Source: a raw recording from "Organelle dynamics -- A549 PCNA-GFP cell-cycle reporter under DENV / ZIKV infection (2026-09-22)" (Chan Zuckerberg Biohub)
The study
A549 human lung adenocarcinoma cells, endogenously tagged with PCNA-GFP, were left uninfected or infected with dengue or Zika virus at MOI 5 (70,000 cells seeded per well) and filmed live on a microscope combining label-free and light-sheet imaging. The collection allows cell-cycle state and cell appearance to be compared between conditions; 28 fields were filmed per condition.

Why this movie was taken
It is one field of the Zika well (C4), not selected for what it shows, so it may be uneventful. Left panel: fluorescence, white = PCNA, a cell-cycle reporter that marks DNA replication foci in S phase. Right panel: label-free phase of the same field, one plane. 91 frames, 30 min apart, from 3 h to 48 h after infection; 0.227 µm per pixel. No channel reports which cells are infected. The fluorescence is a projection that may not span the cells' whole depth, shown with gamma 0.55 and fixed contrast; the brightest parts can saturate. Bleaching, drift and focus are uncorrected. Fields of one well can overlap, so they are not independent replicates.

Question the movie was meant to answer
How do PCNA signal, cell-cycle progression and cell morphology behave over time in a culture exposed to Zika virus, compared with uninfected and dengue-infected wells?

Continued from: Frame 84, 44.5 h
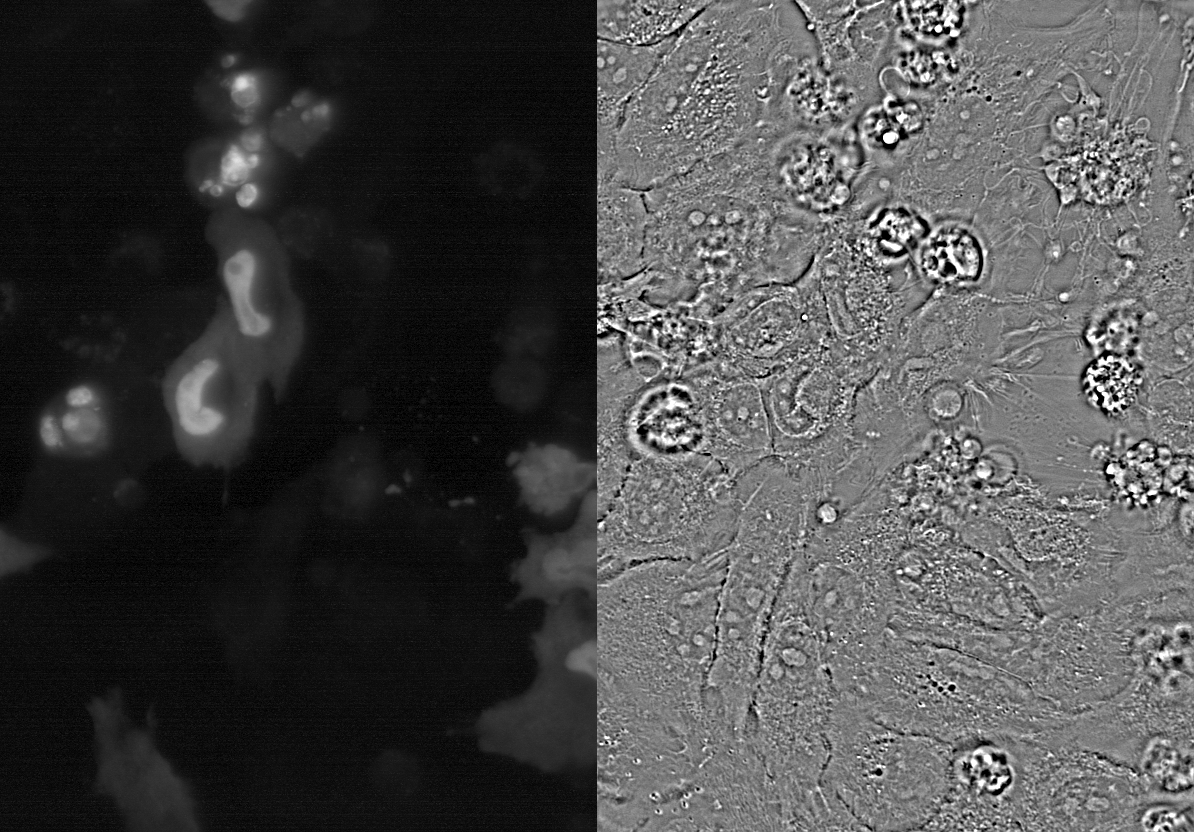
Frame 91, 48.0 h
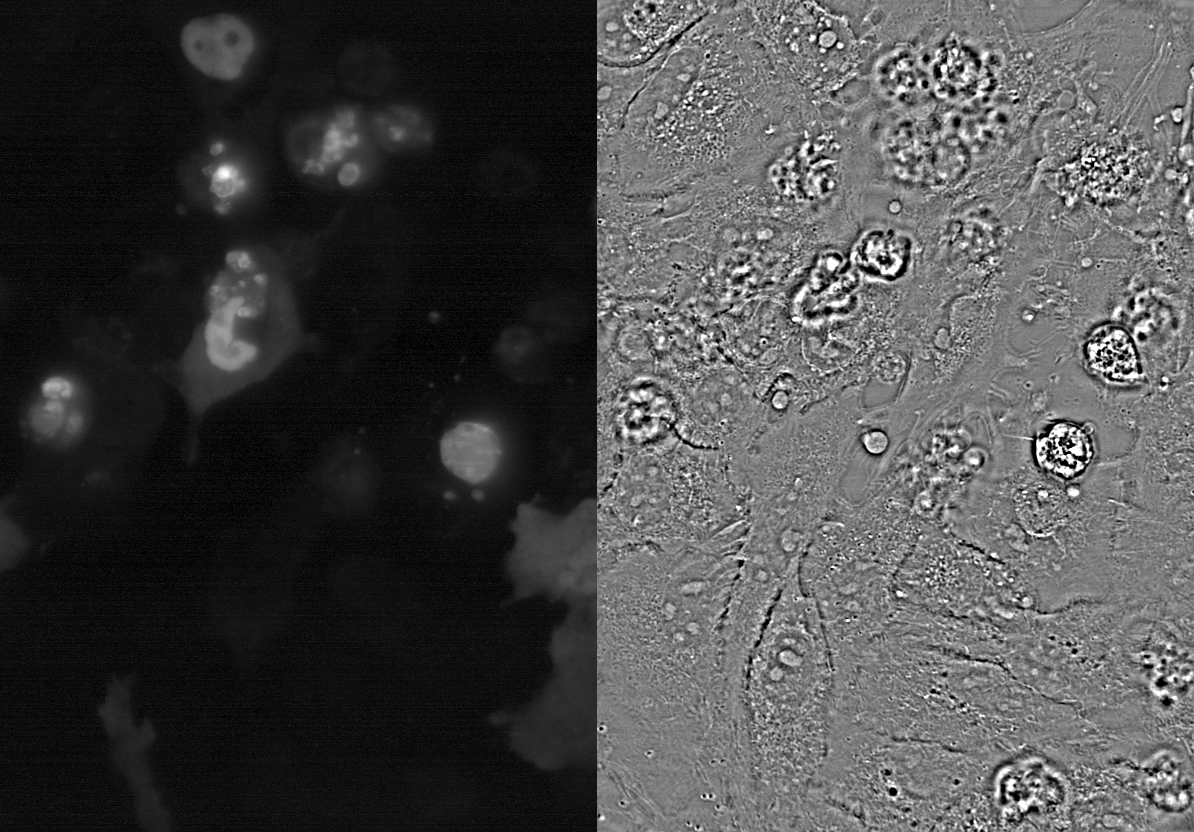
The upper distorted sister dies, probably by apoptosis, about 33 h after its division and without ever showing replication foci. At 45.5 h it still stretches a pointed process toward the older corpses and its curved nucleus is smooth and intact; by 46.0 h the cell has contracted and its PCNA lies in several rounded bodies. The remains stay pressed against the lower sister, whether attached, overlapping or being engulfed. That sister survives at 35.5 h after division without foci, making G1 arrest likely; its nucleus still wraps a PCNA-poor zone and it extends a new tail, so the distortion has not stopped motility.

The right-hand cell that collapsed at 44.5 h shifts and compacts into a sphere, with PCNA throughout rather than in separate nuclear bodies. My apoptosis reading was therefore too firm, although 3.5 h without division also argues against normal mitosis.

A smooth, replication-free nucleus enters from above, and many unlabelled cells remain spread. The culture ends with continuing death and no clear division. Three uninfected fields instead end as nearly continuous sheets with few corpses, while a dengue field ends as damaged as this one. Virus exposure thus probably underlies the loss, though it is not specific to Zika and infection of any one cell is unmarked.

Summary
A549 cells exposed to Zika virus cycled for about a day, then the field shifted toward death. PCNA gathers at replication sites in S phase, becomes smooth when clamps unload, and spreads through the cell at mitosis. Labelled cells divided at 5.0, 9.5, 12.5, 26.0 and 29.0 h. Two sisters born near 5.0 h started S phase about 7 and 12 h later and divided about 21 and 24 h after birth, with G2 lasting about 2 h. Three S phases seen from start to finish took about 9.5-12.5 h. Three other nuclei kept fine foci for 14-17.5 h without late-S clusters; two of them then died and one left view. The first labelled cell died at 19.5 h, and from 28.0 h deaths accumulated: cells contracted and blebbed within 30-60 min, and most labelled corpses held PCNA in separate bodies, consistent with apoptosis. No labelled nucleus entered S phase after 18.0 h, and none showed foci after 32.0 h. By 48.0 h corpses were scattered through a thinned sheet, although many unlabelled cells remained spread.

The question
Partly answered. S phase, G2 and mitosis continued to about 29 h (13.5 and 24.5 h frames), so exposure imposed no immediate arrest. Later, foci vanished from the few labelled survivors and death outpaced visible division (31.0 and 48.0 h frames). This is not a well-wide replication block: in another Zika field a nucleus began S phase near 27 h, finished near 43 h, and other nuclei held foci at 48 h. In one uninfected field S phases took about 14-17 h and G1 about 7-24 h, so the long S phases here are unusual mainly for lacking late-S clusters. Three uninfected fields ended as nearly continuous sheets with few corpses, so light or crowding alone probably does not explain the loss. One dengue field also lost many cells, so the death is not specific to Zika. Infection is unmarked, labelled cells are few, and one well per condition was examined.

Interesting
1. Both sisters born at 12.5 h kept misshapen nuclei, later curved around PCNA-poor zones, and showed no foci for over 33 h (24.5-48.0 h), longer than any G1 timed in the uninfected field. Zika gathers in perinuclear factories in Vero cells [PMC5915449], and these could press on the nuclei, or a faulty mitosis could have caused both arrest and distortion. The association is firm, the cause speculative: lobed nuclei after mitosis also occur in uninfected cells, which then replicated. Staining for NS3 or dsRNA, ER, p21 and lamin would separate these.

2. Two cells died after unusually drawn-out replication: one whose foci weakened from 27.0 h after 15 h (dead by 30.0 h), and a migrating, vacuolated cell still carrying foci after 14 h (32.0-33.0 h). Replication stress could contribute, but other cells died outside S phase, so S phase was not required. Confidence is moderate. γH2AX, EdU incorporation, cleaved caspase-3 and viral antigen, with caspase inhibition, would test this.

3. Several later deaths occurred near the first corpse (31.0 and 48.0 h). Local viral spread or death signals could explain this, as could chance. Confidence is low. Spatial statistics across fields, matched mock wells and a live infection reporter would test it.

